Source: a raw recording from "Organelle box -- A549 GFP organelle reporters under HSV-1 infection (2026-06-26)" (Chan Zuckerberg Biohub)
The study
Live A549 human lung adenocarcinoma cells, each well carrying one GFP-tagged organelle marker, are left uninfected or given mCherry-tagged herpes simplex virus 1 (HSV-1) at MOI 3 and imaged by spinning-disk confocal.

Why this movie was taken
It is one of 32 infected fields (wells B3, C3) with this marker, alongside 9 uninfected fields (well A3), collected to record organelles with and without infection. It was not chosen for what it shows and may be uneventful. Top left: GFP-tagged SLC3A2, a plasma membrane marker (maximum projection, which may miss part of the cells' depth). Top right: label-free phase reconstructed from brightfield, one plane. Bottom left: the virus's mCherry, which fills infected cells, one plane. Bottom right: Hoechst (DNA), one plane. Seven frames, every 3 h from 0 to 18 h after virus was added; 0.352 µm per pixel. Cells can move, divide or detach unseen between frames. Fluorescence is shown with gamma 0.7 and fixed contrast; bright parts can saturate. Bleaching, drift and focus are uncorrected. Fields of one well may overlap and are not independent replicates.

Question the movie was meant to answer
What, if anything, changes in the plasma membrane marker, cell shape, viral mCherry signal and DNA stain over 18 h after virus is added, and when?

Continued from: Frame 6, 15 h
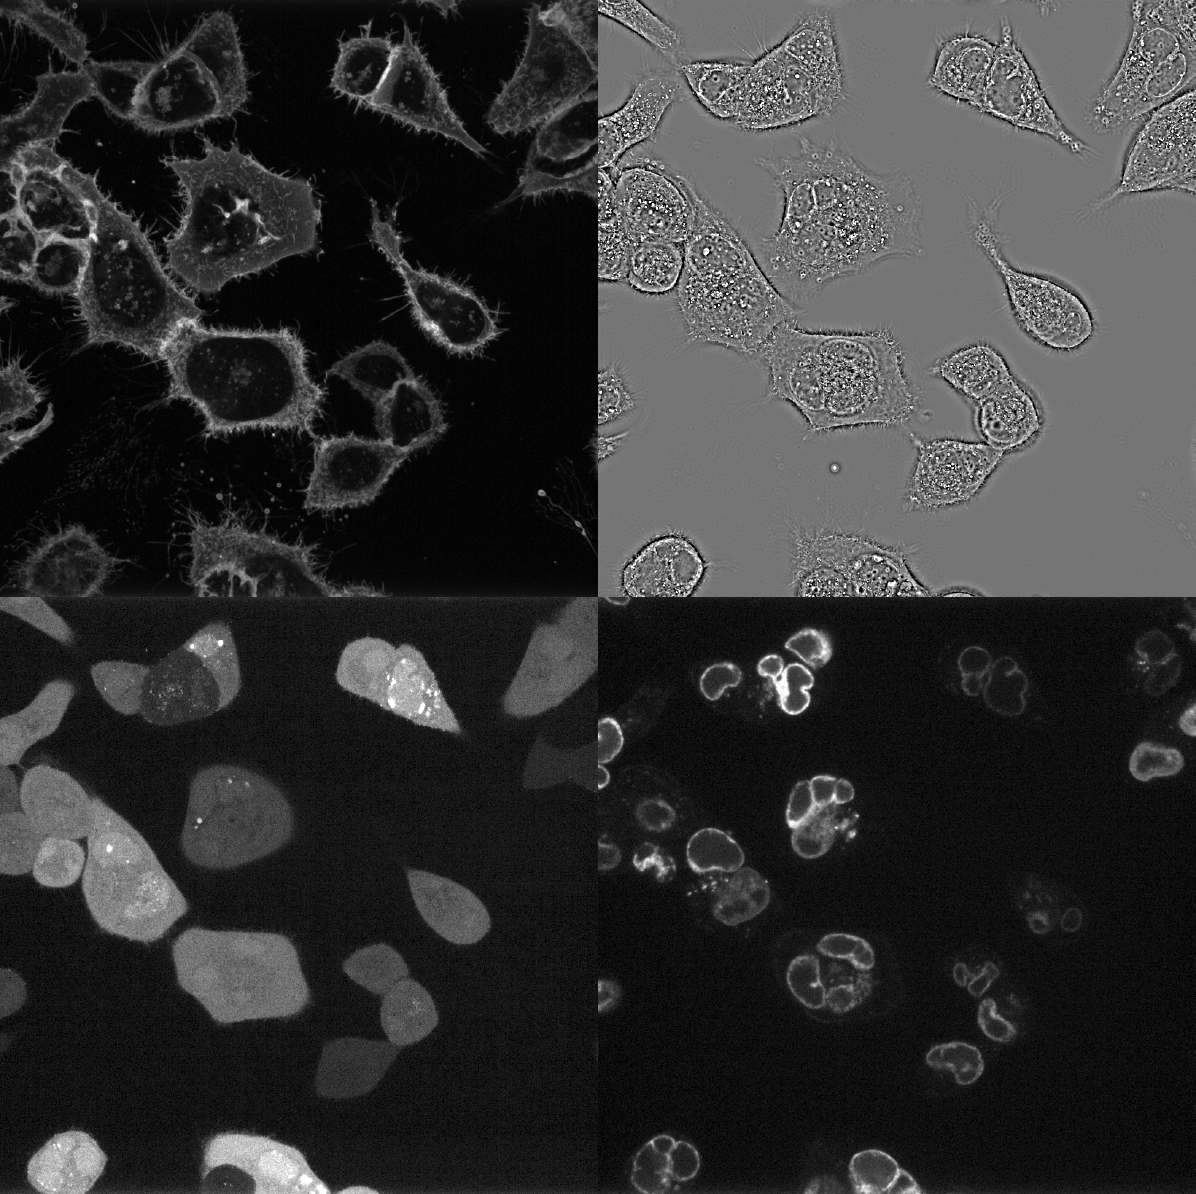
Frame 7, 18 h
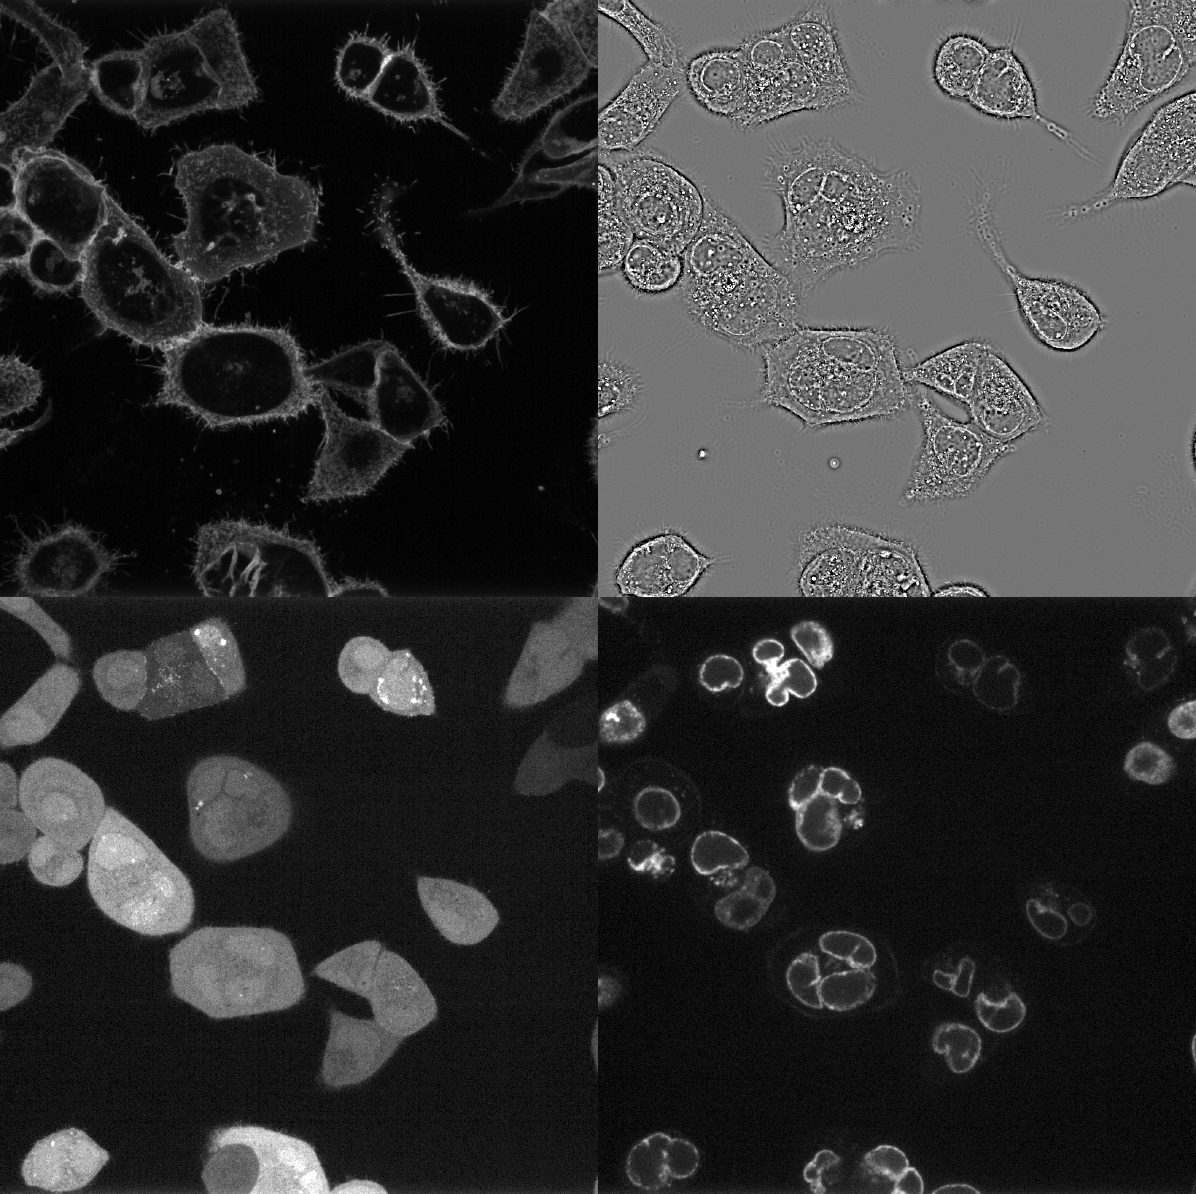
Infection continues without visible mass lysis by 18 h, while surface SLC3A2 keeps fading. Its median signal over cells is now about half its 0 h value, and it has dimmed further in the broad cells' flat margins; three uninfected fields hold level or brighten, so bleaching is an unlikely cause. Reduced host synthesis after viral shutoff of host mRNA [PMC7925104], or loss from the surface, could explain this.

Nuclei of the upper broad cell and a raised crowded-island cell now stand out in mCherry. The syncytium's third nucleus gains a clearer Hoechst rim, as does the enlarged lower nucleus of the upper broad cell. This fits replication compartments still growing, though focus contributes.

The small pair and the late-positive cell below it brighten and spread, so reporter accumulation doesn't force rounding. The upper pair instead contracts, its right cell's process thinning to a tail. Both pairs keep their partitions, as does the dim cell between brighter neighbours in the upper island, so 18 h of viral expression does not guarantee fusion.

The upper broad cell's SLC3A2 mass dims and thins but keeps a branched core, while the lower one's puncta give way to a branched clump. That gain doesn't fit passive contact remnants alone; trafficking endosomes or shifting membrane folds may contribute. The lower-edge mCherry-poor region brightens and now shows its own rimmed nucleus, so it is probably a separate, late-infected cell lying against or inside its neighbour.

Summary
These A549 cells use SLC3A2-bearing membrane for contacts and adhesion, and HSV-1 reorganises both the cells and their nuclei while most stay attached. At 0 h, flat islands have no mCherry. By 3 to 6 h many cells contract, leaving retraction fibres and losing contacts; SLC3A2-covered area falls from 65% of the field to 42% at 6 h and 31% at 18 h, while three uninfected fields fill to 92 to 100%. mCherry is just above background in two cells at 3 h, plain in them and faint in several others at 6 h, spreads at 9 h and is clear in the late cells by 15 h. Delivered dose, cell state or secondary spread could explain the lag.

From 6 h, and perhaps 3 h, Hoechst gathers into rims around cleared nuclear interiors, consistent with viral replication compartments displacing host chromatin [PMC6832731]. The central island loses internal SLC3A2 partitions at 9 and 12 h and becomes one evenly mCherry-filled body with at least three nuclei, probably by glycoprotein-driven fusion. Other infected pairs stay separate. Several rounded cells spread or elongate again by 12 to 18 h, so contraction is not simply progressive death. No mass lysis is visible by 18 h.

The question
The movie answers much of it. Reporter is absent at 0 h, barely detectable in two cells at 3 h, in about nine at 6 h, and widespread by 15 h. Nuclear rims appear in some cells by 6 h and in most measured nuclei from 12 h; uninfected nuclei almost never show them. Shape changes begin at 3 h and are broad by 6 h, partly reversing in some cells. SLC3A2 leaves island contacts, marks retraction fibres and disappears from selected partitions at 9 and 12 h. Its median signal over cells also falls by about half by 18 h, as in two other infected fields but in none of three uninfected ones. Dark SLC3A2 centres probably reflect limited projection depth, but the dimming of flat margins after 12 h does not. The contraction and dimming therefore go with infection, though each condition sits in its own wells, and 3 h gaps leave exact onset and fusion unseen.

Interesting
1. Nuclei sharing one outline progress unequally. In both broad cells at 9 h, some nuclei are rimmed while a larger one stays textured; the upper cell's large nucleus clears by 18 h, but the lower cell's lags. In the upper cell, a faintly mCherry-positive round neighbour disappears between 6 and 9 h as the rimmed nuclei arrive, so an advanced infected cell probably fused with a less advanced one, leaving each nucleus on its own schedule. Moderate confidence; test with ICP8 staining, z-stacks and faster imaging.

2. Fusion is selective. The central island merges, whereas the upper pair stays partitioned despite strong mCherry in both cells. Fusion is usually rare in HSV-1 infection [PMC5962101]; surface gB or receptor levels, or contact age, may matter. The central fusion is fairly secure, the cause speculative; mix cells carrying two cytoplasmic dyes and stain surface gB.

3. Contraction precedes clear reporter and can reverse: the isolated cell collapses at 6 h, turns clearly positive at 12 h and elongates by 15 h. Uninfected fields round cells mainly in mitosis and show no such field-wide retreat, so early viral activity is the likelier cause, with inoculum handling not excluded. The sequence is secure, the cause moderately so; compare mock and UV-inactivated virus while imaging actin.

